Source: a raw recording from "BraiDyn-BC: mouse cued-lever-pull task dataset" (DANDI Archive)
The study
An open dataset in which 25 water-restricted, head-fixed mice learned over 15 sessions to pull a lever with the right forelimb within 1 s of a tone and hold it for a water drop. It was collected to relate cortex-wide activity to movement and to behavioural change during learning.

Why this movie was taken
One excerpt of many, not chosen for its content. Awake male VG1-GC#60 (VGluT1-Cre::Ai162, 128 days), training day 14 of 15; GCaMP6s in excitatory neurons, imaged through intact skull (population signal, not single cells). Olfactory bulbs top, visual cortex bottom, left hemisphere left. Left panel: blue-excited fluorescence, fixed contrast. Right panel: blue minus violet dF/F (brighter = more active; some vessel signal remains), against each pixel's 25th percentile in the clip, -4.5% black to +19.8% white. Each frame averages 9 raw frames (about 0.3 s); 0-59.4 s; no spatial scale. Tones with successful pulls: 3.8, 31.4, 49.8 s; water: 4.4, 31.7, 50.1 s. Longer pulls: 4.3-6.2, 24.9-26.8, 31.6-33.7, 50.0-51.7, 52.0-53.7 s, with shorter ones between. Licks mainly 4.0-5.8, 31.7-33.4, 49.9-51.3 s. Body movement (2 s means, 1 = session average) is highest at 4-6, 26-28, 32-34 and 50-54 s.

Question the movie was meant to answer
How does activity across dorsal cortex vary over time and place in relation to tones, pulls, licking, water and body movement?

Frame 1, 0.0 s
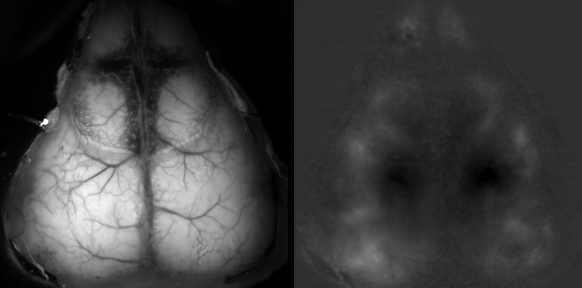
The dorsal cortex of an awake, head-fixed mouse is at work here, seen through intact skull from the olfactory bulbs to visual cortex. Its excitatory neurons carry GCaMP6s, which brightens when spiking lets calcium into the cell; each point pools many cells and their processes and lags their firing by a few tenths of a second. Motor and premotor areas lie frontally, limb, mouth and whisker somatosensory areas behind and lateral, and retrosplenial and visual areas posteriorly, linked by long-range and callosal axons and set by thalamic and arousal inputs. After nearly 14 sessions, tone, pull and lick should engage this network in sequence; the recording can show where and when, but not which area drives which.

Before the first tone at 3.8 s, the cortex is not uniformly idle. Paired medial patches, probably hindlimb-trunk sensorimotor cortex, sit below their own low baseline, deeper on the right, while lateral, probably orofacial, somatosensory spots, the posterolateral, probably visual, cortex (stronger on the left) and the olfactory bulbs are modestly raised. The near-mirror symmetry suggests shared callosal or thalamic drive, perhaps a quiet-limb state with ongoing whisking or sniffing, although residual blood-volume signal could deepen the dark patches.

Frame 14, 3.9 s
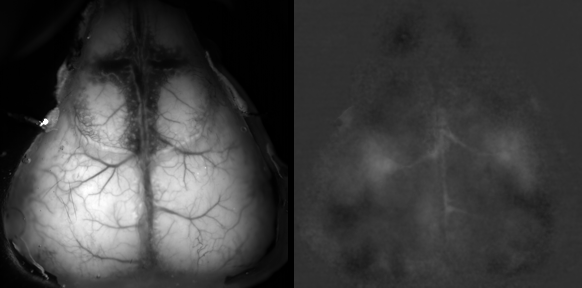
The cortex moves through several brief, largely bilateral activity states before the tone, so the opening pattern was not a stable resting state. Visual cortex flares at 0.3 s, to about 9% on the left and 3% on the right, while the medial limb-trunk patches stay suppressed; by 0.9 s right visual cortex is itself at a trough. So short a flare, with no cue, suggests spontaneous visual drive such as an eye movement or a change in arousal. Paired frontal, probably premotor, areas rise by 1.2 s while limb-trunk cortex stays low; its deeper trough shifts from right to left. Those patches have largely recovered by 1.8 s, and lateral and posterior cortex then fall below baseline.

Paired sensorimotor patches, probably forelimb cortex and slightly lateral to the earlier troughs, now rise, most strongly on the left, contralateral to the pulling forelimb. They climb steadily from about 3.0 s, so the 3.8 s tone cannot have started them. The lever is still unmoved and body movement is low (0.4) from 2 to 4 s, so preparation or a subtle postural adjustment fits better than an overt limb movement. The tone is too recent to judge its effect, and the bright midline sinus and veins point to a blood contribution.

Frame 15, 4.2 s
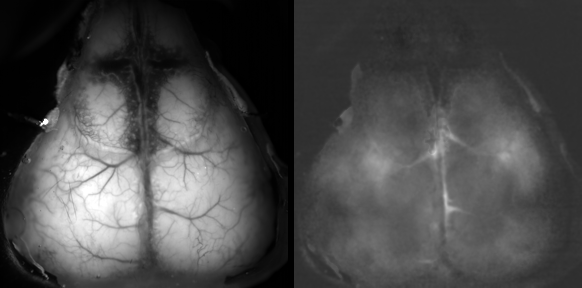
The cortex shifts within about 0.3 s from a focal sensorimotor response to broad bilateral activation as the mouse begins licking and moves into its pull. The paired limb patches stay the strongest cortical sites, but the rise now extends into lateral, probably orofacial, somatosensory cortex and forward into motor and premotor cortex. Posterolateral, probably visual, areas recover from below baseline to modestly above it, while medial parietal cortex rises less and the olfactory bulbs stay low.

Motor commands, limb and tongue feedback, and an arousal signal accompanying the tone probably combine here; this timing cannot separate them. Water arrives only at about 4.4 s, so given the indicator's lag, reward is unlikely to explain the spread. The left-sided bias has weakened, so this is not simply a right-forelimb command. The sinus, its veins and the bone margins also brighten, so movement or incomplete blood correction probably inflates some of the widespread rise.

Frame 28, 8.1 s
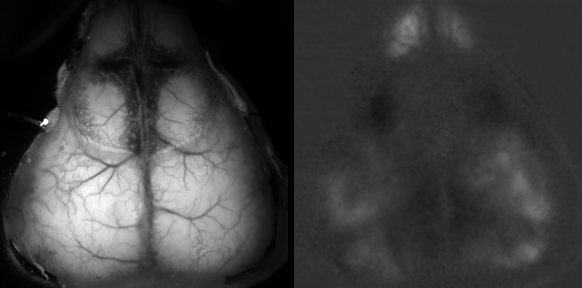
The cortex sustains its movement-related state through the hold and licking, then withdraws from front to back once they end, passing from a limb-mouth pattern to one that is probably sniffing and whisking. Forelimb cortex is already near its plateau at 4.8 s on the left and climbs a little further on the right, while hindlimb-trunk cortex behind it keeps growing through the hold, from about 9% to 14% on the left by 6.0 s; orofacial cortex and lateral frontal motor cortex stay raised. Continuing motor output, limb and tongue feedback, postural bracing and reward-related arousal could all feed this; water arrived during it, but no separate water response stands out.

Licking stops near 5.8 s and the lever is released near 6.2 s; by 6.9 s frontal cortex has faded, while posterior somatosensory cortex, probably trunk and whisker areas, stays active. The olfactory bulbs, flat through the licking, begin rising at 6.0 s, before release, and peak at 7.2-7.8 s, more on the left, perhaps as sniffing drives mitral and tufted cells. By 8.1 s, lateral whisker and visual areas remain raised, while paired frontal motor patches fall below baseline, deeper on the left. That dip may be reduced firing after movement or residual blood signal.

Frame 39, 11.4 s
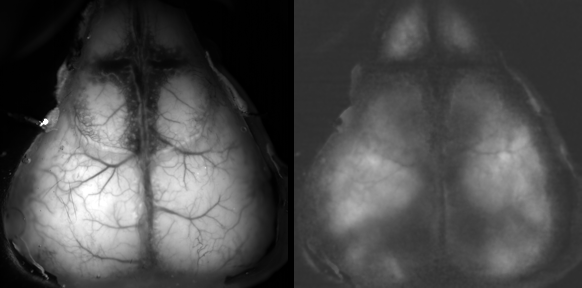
The cortex drops into a quiet state and then re-enters a movement-like one with an uncued pull and lick, without tone or water. The olfactory bulbs fade by 9.3 s, which fits a pause in sniffing. The paired medial limb-trunk patches dip at 8.7 s, leaving mainly right lateral, probably whisker, cortex active. Right visual cortex falls below baseline at 9.3-9.6 s while the left stays slightly raised, so the hemispheres are not locked together.

The mouse pulls the lever from 10.4 to 11.3 s and licks from 10.5 to 10.9 s. Limb and lateral somatosensory cortex start to rise on both sides at 10.2 s and reach about 10% by 11.4 s, with weaker frontal motor recruitment; medial parietal-retrosplenial cortex stays low. Motor output, limb and tongue feedback and arousal probably combine, and reward is not needed. The bulbs dip to or below baseline at 10.8 s, during the licks, and rise only afterwards, reaching 4-5% by 11.4 s as visual cortex joins.

The sinus and its veins brighten first, perhaps through venous pressure or incomplete blood correction, but fade by 11.4 s as cortex keeps rising. Vessel signal alone therefore does not explain the cortical pattern.

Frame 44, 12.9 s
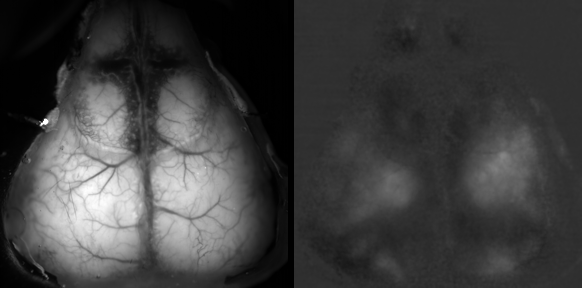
The cortex leaves its uncued active state from front to back, as it did after the rewarded pull. The lever is released at about 11.3 s; frontal motor cortex is already weakening at 11.7 s and near baseline by 12.0 s, and paired medial frontal patches dip below it by 12.6 s. With no water here, reward is not needed for this sequence; the end of a movement bout or falling arousal could explain it, though a delayed blood signal may deepen the dip.

Left posterolateral, probably whisker, cortex peaks around 11.4 s and the olfactory bulbs at 11.7-12.0 s. The bulbs drop sharply at 12.3 s and fall below baseline by 12.9 s, which would fit sniffing stopping. A brief pull at 12.2 s coincides with a small rebound of limb cortex at 12.3 s, interrupting its decline. Left somatosensory activity then shrinks to a medial, probably trunk-hindlimb, patch, while the right stays broader and stronger (about 7% against 2% in forelimb cortex at 12.9 s), the side opposite to what a right-forelimb pull alone should favour. Left-sided bracing or touch could add to it; slow GCaMP6s decay may prolong the patches but does not readily explain the hemispheric difference. Small visual patches persist weakly on both sides.

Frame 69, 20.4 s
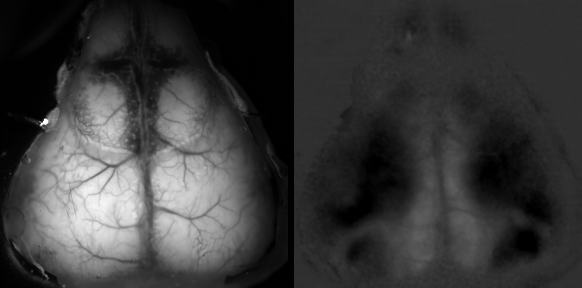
With no tone or water, the cortex moves through two brief pulls and a probable sniffing bout into an opposite, midline-dominated state. By 14.1 s the sensorimotor patches have collapsed, the left below baseline, so the earlier hemispheric difference was brief. Right visual cortex is raised almost alone at 15.3 s. A brief pull at 16.1 s is followed within about 0.4 s by limb cortex, reaching 3-5%, and by a stronger right visual peak near 10%; the bulbs climb after it, to 17.1 s, probably as the mouse sniffs. A second brief pull at 17.8 s brings limb-trunk cortex up on both sides to 5-8% at 18.0-18.3 s, through limb output and feedback, and this lasts to 19.2 s as the bulbs fade, while visual cortex falls, first on the left.

By 20.4 s somatosensory cortex and parts of visual cortex are deeply suppressed on both sides, while retrosplenial cortex rises by about 3%, its activity tapering forward along the midline, with a weaker strip, probably parietal association cortex, between the two troughs. In rats, retrosplenial cortex is a prominent node of a default-mode network (PMC9931216); whether this state is its counterpart is a guess. Reduced thalamic drive during quiet behaviour could produce the split; delayed blood signal may deepen the troughs, but the sinus stays dark beside the raised cortex.

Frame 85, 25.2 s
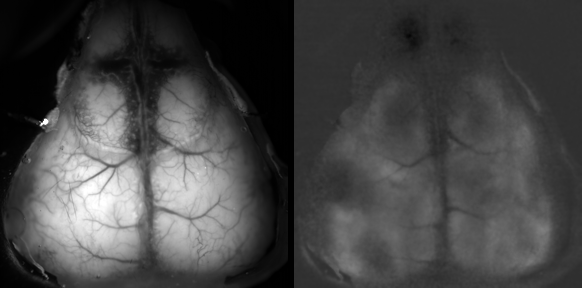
The cortex oscillates between suppression and partial recovery, sinks into its deepest limb trough, and escapes it through a sudden visual burst just before an uncued pull. Somatosensory cortex recovers partly at 21.3 s and dips again by 22.2 s as retrosplenial and left posterior, probably visual, cortex rise. A brief pull at 22.4 s lifts it only to about 1%, with retrosplenial and visual areas raised on both sides by 22.8 s.

Limb-trunk cortex then falls to the display floor from 23.7 to 24.6 s, while paired anterolateral frontal, probably premotor or orofacial motor, areas strengthen. At 24.6 s visual cortex on both sides jumps within one 0.3 s step to about 13%, with retrosplenial cortex at 5-6% and limb cortex still silenced, then drops back to 2-4%. Because limb cortex stays at its floor, a flash of stray light or a general vascular change cannot explain it; an eye movement, a change in arousal or a spontaneous thalamic volley could. It precedes the pull at 24.9 s, so preparation is possible, but a similar frontal-up, limb-down pattern at 1.2 s led to no immediate pull.

By 25.2 s nearly all dorsal cortex is raised, except a left lateral, probably whisker, patch; the bulbs remain low. Motor output, limb feedback and arousal probably combine, without tone or reward. The sinus and veins stay dark, so vessel signal does not explain this rise.

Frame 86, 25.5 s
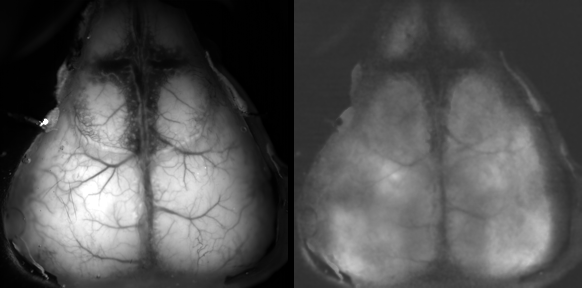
The uncued pull, about 0.6 s old, now coincides with nearly the whole dorsal cortex rising together, and limb cortex, the most suppressed region a second ago, catches up. Left sensorimotor cortex, contralateral to the pulling limb, gains a small, sharp peak, probably in the limb area, while its right counterpart rises as much on average but more diffusely. This fits right-limb feedback and motor output added to a shared bilateral drive, although two-sided bracing could also contribute. Frontal motor cortex rises on both sides, and the left lateral, probably whisker, patch begins to fill in.

Posterolateral, probably visual, cortex is strongest, at about 13% on the right, and the olfactory bulbs jump from below baseline to clearly raised, more on the left. Neither is needed to move the lever, so an arousal surge with sniffing and whisking is likely. GCaMP6s lag may place some of this firing nearer pull onset. The sinus stays relatively dark, so blood signal adds little.

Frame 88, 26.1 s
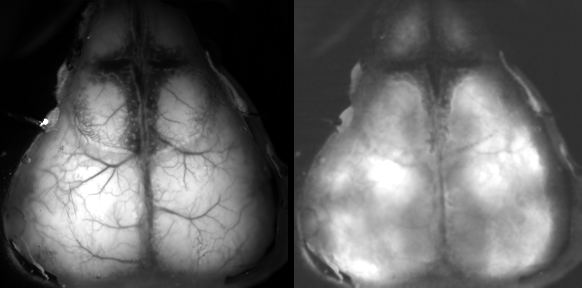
While the mouse holds the uncued pull, the shared cortical rise resolves into a limb-centred pattern on both sides. The small left limb-area peak grows within 0.6 s into a broad patch that reaches the top of the display range, overtaking posterolateral visual cortex. Its right counterpart is almost as strong, with both hemispheres averaging about 16% over limb cortex, but it is patchier, with a smaller area at the ceiling. A right-forelimb output and feedback component on top of a two-sided drive fits the left focus, but the near-equal averages make the contralateral bias weak; recurrent excitation may spread the response, and slow GCaMP6s accumulates calcium signal from sustained firing.

Right lateral somatosensory cortex, probably mouth or forelimb, and right frontal motor cortex exceed their left partners (19% against 15%, and 15% against 10%), so the movement is probably not confined to the right forelimb. The mouse touches the lick spout at 25.9 s, so mouth movement probably contributes, and bracing could add to it. Retrosplenial and medial parietal cortex rise less, and the bulbs level off, so a uniform arousal surge is not enough to explain this. The sinus and veins now brighten too, so blood signal may inflate the shared part, but not readily the patchy limb and lateral peaks.

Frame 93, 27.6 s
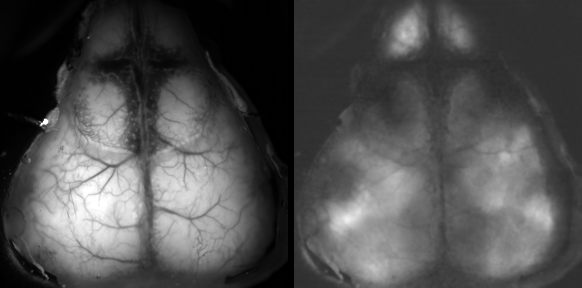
The cortex leaves the uncued pull from front to back again, while a probable sniffing-whisking state takes over. The left limb patch stays near its peak through 26.4-26.7 s, but frontal motor cortex has begun to slip by 26.4 s, before lever release at about 26.8 s, and has lost about a quarter of its signal by 26.7 s. Given GCaMP6s lag, motor firing probably declined before release, so release feedback did not start the withdrawal. Limb cortex then fades over about a second, and frontal cortex falls almost to baseline by 27.6 s, lowest at its left lateral edge.

Against this decline, the olfactory bulbs climb from 26.7 s and stay high, more on the left, and paired posterolateral, probably whisker, bands sharpen as the visual area behind them fades. This repeats the sequence after the rewarded pull, so water is not required. Body movement remains high, so the animal has probably changed behaviour rather than become still. The sinus and veins darken from 27.0 s, so blood signal may exaggerate the general fall, but not the bulb rise.

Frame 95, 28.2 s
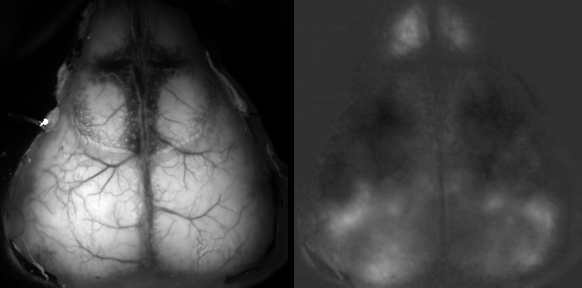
The cortex completes its withdrawal from the movement state as the suppression that began in frontal cortex sweeps back into limb and trunk cortex. At 27.9 s the limb patches are already much weaker while right frontal motor cortex joins the left in dipping; by 28.2 s frontal motor, limb and anterior lateral somatosensory cortex are low or below baseline on both sides. The high-movement period ends at about 28 s, so motor output and limb feedback have probably stopped together. Passive GCaMP6s decay should only return signal towards baseline, so the dip below it points to reduced thalamic drive, local inhibition or a delayed blood signal.

Paired posterolateral, probably whisker, cortex outlasts this, stronger on the left, with a left posterior, probably visual, spot and small medial, probably parietal, foci. The olfactory bulbs weaken but stay raised, so sniffing and whisking probably wind down later than limb movement. This regional survival argues against a purely global vascular drop.

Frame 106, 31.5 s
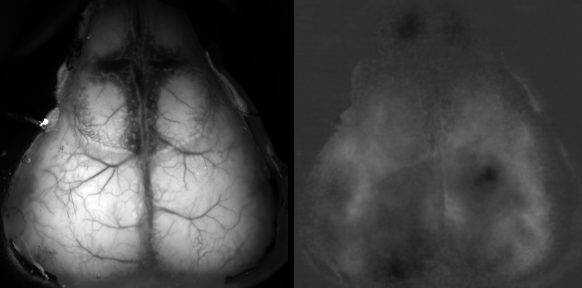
Cortex passes through a low, fragmented state, then re-engages around the 31.4 s tone from a different starting pattern than in the first trial. Lateral somatosensory cortex is suppressed at 28.5-28.8 s, while whisker and visual activity lingers, fading on the right by 29.4 s and more slowly on the left. The olfactory bulbs fade too, rise again at 30.0-30.3 s, probably with a sniffing bout, and are below baseline from 31.2 s. Medial posterior cortex sinks on both sides at 30.9 s.

By 31.5 s frontal motor, forelimb and lateral, probably orofacial and whisker, somatosensory cortex rise bilaterally, the lateral sites slightly strongest. Left lateral, forelimb and frontal cortex already climb to 2-3% at 31.2 s, in a sample that closes only 0.1 s after the tone begins, so the tone cannot have started all of it; preparation or orofacial movement may contribute, with tone-evoked arousal or early pull commands possibly added. A small right trunk-limb focus stays suppressed from 28.8 s, whereas before the first tone forelimb cortex led and trunk cortex was not suppressed; the pull begins only at 31.6 s, so limb feedback has hardly started. A brightening sinus and vein suggest some blood signal.

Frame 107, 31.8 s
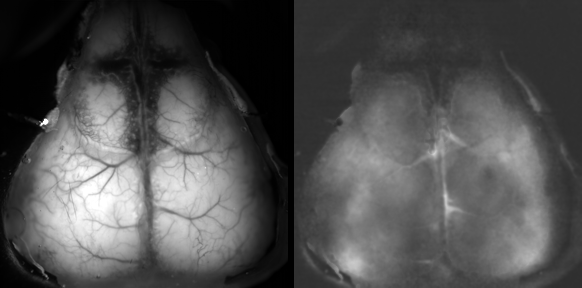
The cortex ignites broadly within about 0.3 s as the cued pull and licking begin. The rise is layered onto the lateral pattern already present, but paired forelimb foci double in the same step, to 10-11%, so limb cortex joins at once rather than later. Only the posterolateral, probably visual, spots are as strong or stronger, at 12-14%, with the right lateral, probably orofacial, band close behind and frontal motor cortex raised on both sides. Medial hindlimb-trunk cortex lags, most on the right, where the suppressed focus has recovered only to slightly above baseline.

Tone-evoked arousal, limb and orofacial motor output, and whisking probably combine; the pull is about 0.2 s old, so forelimb activity is likely to include command as well as the first feedback, while trunk feedback still builds. Water arrived at about 31.7 s, so GCaMP6s lag makes reward an unlikely main cause. The olfactory bulbs return from below baseline to slightly above it, perhaps with a sniff. The sinus and its veins brighten sharply, so blood signal probably inflates the shared rise, though not its focal peaks.

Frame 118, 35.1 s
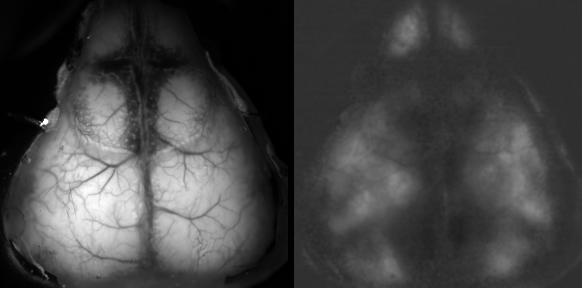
The cortex turns the broad tone-pull ignition into a focal limb-mouth pattern, then withdraws into the post-movement sniffing-like state seen earlier. By 32.4 s a compact left sensorimotor focus, probably forelimb, stands out with a weaker right partner, fitting limb output and feedback that build through the pull; the pairing also allows bracing or licking. Posterolateral, probably visual, cortex peaks with it, more on the left, but fades by 33.6 s during the hold, so it tracks the onset, perhaps arousal, rather than sustained movement.

The paired foci persist to 33.9 s while the sinus darkens and rebrightens, so vessel signal does not explain them. Trunk and whisker cortex behind them strengthens late. Frontal cortex clearly fades only by 34.5 s, after licking and the pull end, and is near baseline by 35.1 s.

The bulbs, close to baseline through the licking, rise from 33.6 s as it ends, stronger on the left, and peak near 34.8 s. Somatosensory and smaller visual patches outlast limb movement as retrosplenial cortex sinks, probably with sniffing and whisking. Reward is shared with the first trial, but no separate water response emerges.

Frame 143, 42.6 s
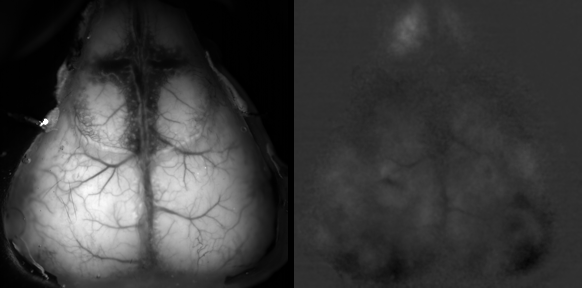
With no tone or water, the cortex winds down, then responds twice to uncued pulls before falling quiet. By 36.3 s the bulbs have faded and frontal motor cortex dips, deeper on the right, while left visual and somatosensory areas linger; right visual cortex sinks to a trough at 37.2 s. A brief pull at 37.4 s brings limb-trunk cortex up on both sides to 5-8% by 37.8 s, with the bulbs following. As this fades, a sharp right posterolateral trough forms by 38.4 s and persists at 39.0 s beside a left trunk-limb patch. Local inhibition or reduced thalamic drive could explain so focal a drop; a general vascular change could not easily.

The mouse then pulls from 38.9 to 40.0 s, and limb-trunk cortex climbs past 10% by 39.6 s, with visual cortex and bulbs joining. The sinus brightens during the climb, so blood signal may add to it, but is dark by 40.2 s while cortex stays high. After release, activity becomes stronger on the right, ipsilateral to the pulling limb, so bracing or whole-body adjustment must add to right-forelimb output and feedback. By 41.4 s lateral sensorimotor cortex is below baseline, deepest on the left, leaving weak medial limb-trunk patches and a small right visual spot. Visual cortex dips bilaterally at 42.0 s; at 42.6 s the left bulb stays raised, so sniffing probably outlasts the cortical response.

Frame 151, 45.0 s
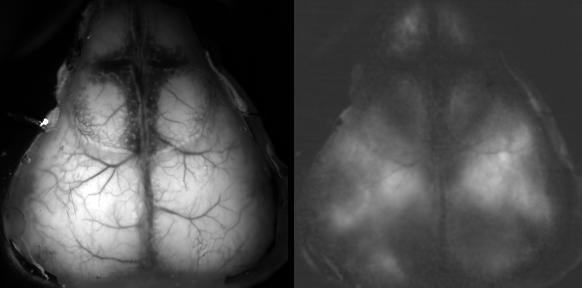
The cortex leaves its quiet state in two somatosensory waves, each tied to short uncued pulls, with no tone or water. Limb-trunk and lateral, probably whisker and mouth, cortex begins to rise on both sides at 43.2 s and reaches 5-8% with a brief pull at 43.5 s; the olfactory bulbs strengthen to a two-sided peak by 43.8 s, which fits a sniffing-whisking bout. The cortical response partly fades by 44.1 s, then returns more strongly, to 7-12%, by 44.7-45.0 s after a pull at 44.1-44.4 s and as another starts at 45.0 s, while the bulbs stay weaker, so the second wave is not simply sniff-linked. Renewed limb output and feedback are likely, with leftover GCaMP6s calcium signal perhaps adding to its height.

Right limb-trunk cortex is broader and stronger, so right-forelimb movement alone is not enough, and left-sided bracing or a postural shift probably accompanies the pulls. Frontal motor cortex rises only modestly and most visual cortex stays near baseline apart from a left posterior spot, so sensory feedback probably outweighs a global arousal surge. The sinus stays dark, so vessel signal does not drive either wave.

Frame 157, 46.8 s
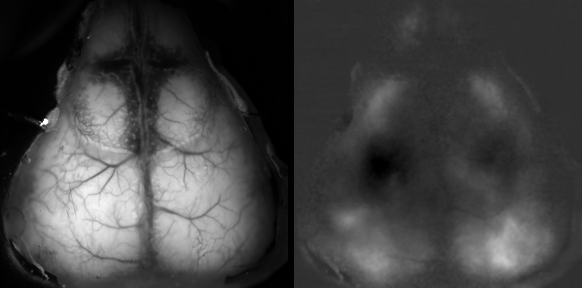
The cortex hands over from limb-driven activity to visual cortex as a run of short pulls ends, then flips into a frontal-up, limb-down state. The second somatosensory wave peaks near 45.3-45.6 s, with a last pull from 45.0 to 45.5 s. Visual cortex on both sides jumps within one 0.3 s step at 45.6 s, to about 10%, and the olfactory bulbs climb as limb-trunk cortex starts to fade, which suggests sniffing and arousal outlasting limb or trunk feedback.

Frontal motor patches dip at 46.2 s, yet by 46.8 s overlapping anterolateral, probably premotor or orofacial motor, areas are raised on both sides. Left sensorimotor cortex, probably forelimb, plunges from 46.5 s to the display floor, with a shallower right trough. Calcium decay alone would not carry it below baseline, so reduced thalamic drive or local inhibition is likely; blood signal may deepen it, but visual cortex stays high, especially on the right, while the bulbs fade.

A similar pattern preceded the 24.9 s pull, but no pull of any length follows here for over 3 s, which weakens a tight link to pull preparation.

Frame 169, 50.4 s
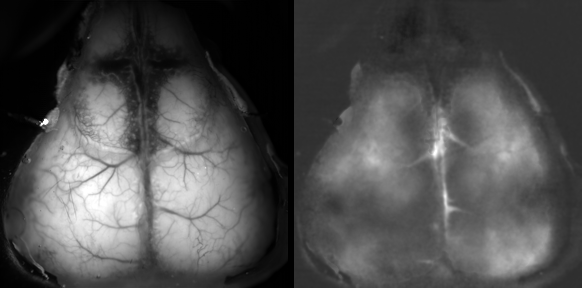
The cortex deepens its quiet, limb-suppressed state, begins leaving it before the tone, then re-engages with the third cued pull. By 48.6 s limb-trunk somatosensory cortex is at the display floor on both sides, while visual cortex is raised bilaterally and anterolateral frontal areas briefly return. Reduced thalamic drive or local inhibition during stillness could produce this split, as raised visual cortex argues against a general blood-volume fall.

Most of the trough has lifted by 49.2 s, so the 49.8 s tone did not start the recovery; spontaneous arousal or preparation might. At 49.8 s weak limb patches appear beside still-low lateral, probably whisker, cortex.

By 50.4 s limb, orofacial and frontal motor cortex are strongly active on both sides, probably through pull and lick commands, feedback and arousal. Medial frontal patches and left posterolateral cortex lag, visual cortex favours the right, and the bulbs stay low, so sniffing is not needed. Water came only 0.3 s earlier. The bright sinus and bone margins suggest motion or blood signal inflates the shared rise.

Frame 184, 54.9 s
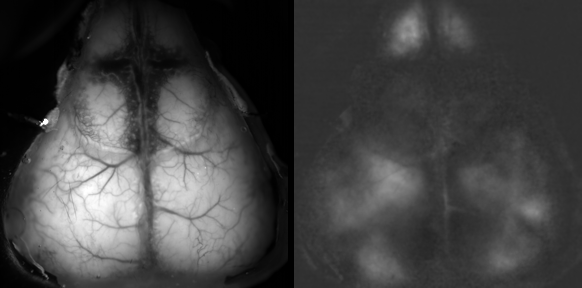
The cortex carries the third rewarded response straight into a second, uncued pull, and withdraws only once both are over. Limb cortex strengthens on both sides to about 15% by 51.0 s. Frontal motor cortex is still raised at 51.6-51.9 s, across the short gap between the pulls, so motor drive probably never lapsed. With the unrewarded pull, limb and trunk cortex nears the display ceiling on the left by 52.2 s and holds there to 53.4 s, as visual cortex rises from about 6% to 11%. Continued output and limb feedback, plus accumulated calcium signal, could explain this without a new reward; brief licks at 52.0-52.3 and 53.3 s may add to it. Midway through the hold the right forelimb area fades, from 16% at 52.8 s to about 10% at 53.7 s, while its left partner stays near 16-17%. The response thus becomes clearly contralateral to the pulling limb late in the hold, as if shared bilateral drive fell away and left right-forelimb output and feedback. The bright sinus could add signal on both sides, but not this difference.

After release near 53.7 s, frontal cortex fades fastest and is near baseline by 54.9 s; weakened limb-trunk, right posterolateral, probably whisker, and visual patches outlast it, strongest in left trunk cortex.

The bulbs, low at 51.0 s during licking, rise from 51.6 s, soon after the main lick bout, and stay high although movement continues. In all three rewarded trials they rise as licking ends, so licking may restrain sniffing, although the brief later licks do not lower them.

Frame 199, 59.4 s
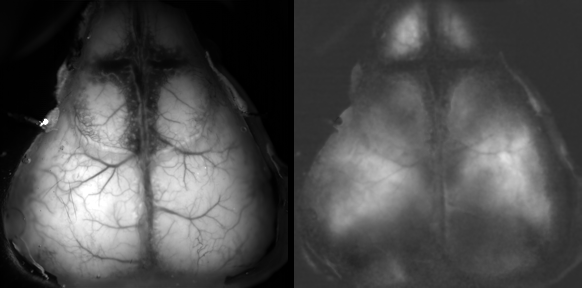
The cortex finishes winding down, then builds a somatosensory-led active state around two short uncued pulls, with no tone or water. By 55.8 s the bulbs have largely faded and right lateral, probably orofacial, sensorimotor cortex is suppressed, while left limb-trunk and right visual patches linger. The right visual patch reverses into a trough by 57.0 s, deepest at 57.6 s, as weak somatosensory bands appear on both sides.

The mouse pulls at 57.6-58.0 s, and limb-trunk and lateral, probably whisker, cortex rises broadly by 57.9 s, about twice as strongly on the left, contralateral to the pulling limb; visual cortex stays low, so this is not a uniform arousal surge. The bulbs climb from 58.2 s and reach 6-10% by 58.8 s, after somatosensory cortex, so sniffing probably joins rather than triggers the state. With a second pull at 58.7-59.1 s the right forelimb-orofacial area jumps from 6% to 14% by 59.4 s, overtaking the left, with frontal motor cortex modestly raised and the left posterolateral band strong. Pull-related output and feedback, first left-led and then joined by bracing or whisking on the other side, fit better than a postural shift alone. The sinus stays darker than the cortex beside it.

Across the clip, rewarded pulls recruit broad sensorimotor activity, similar but often smaller states accompany unrewarded pulls, and no separate water response emerges.

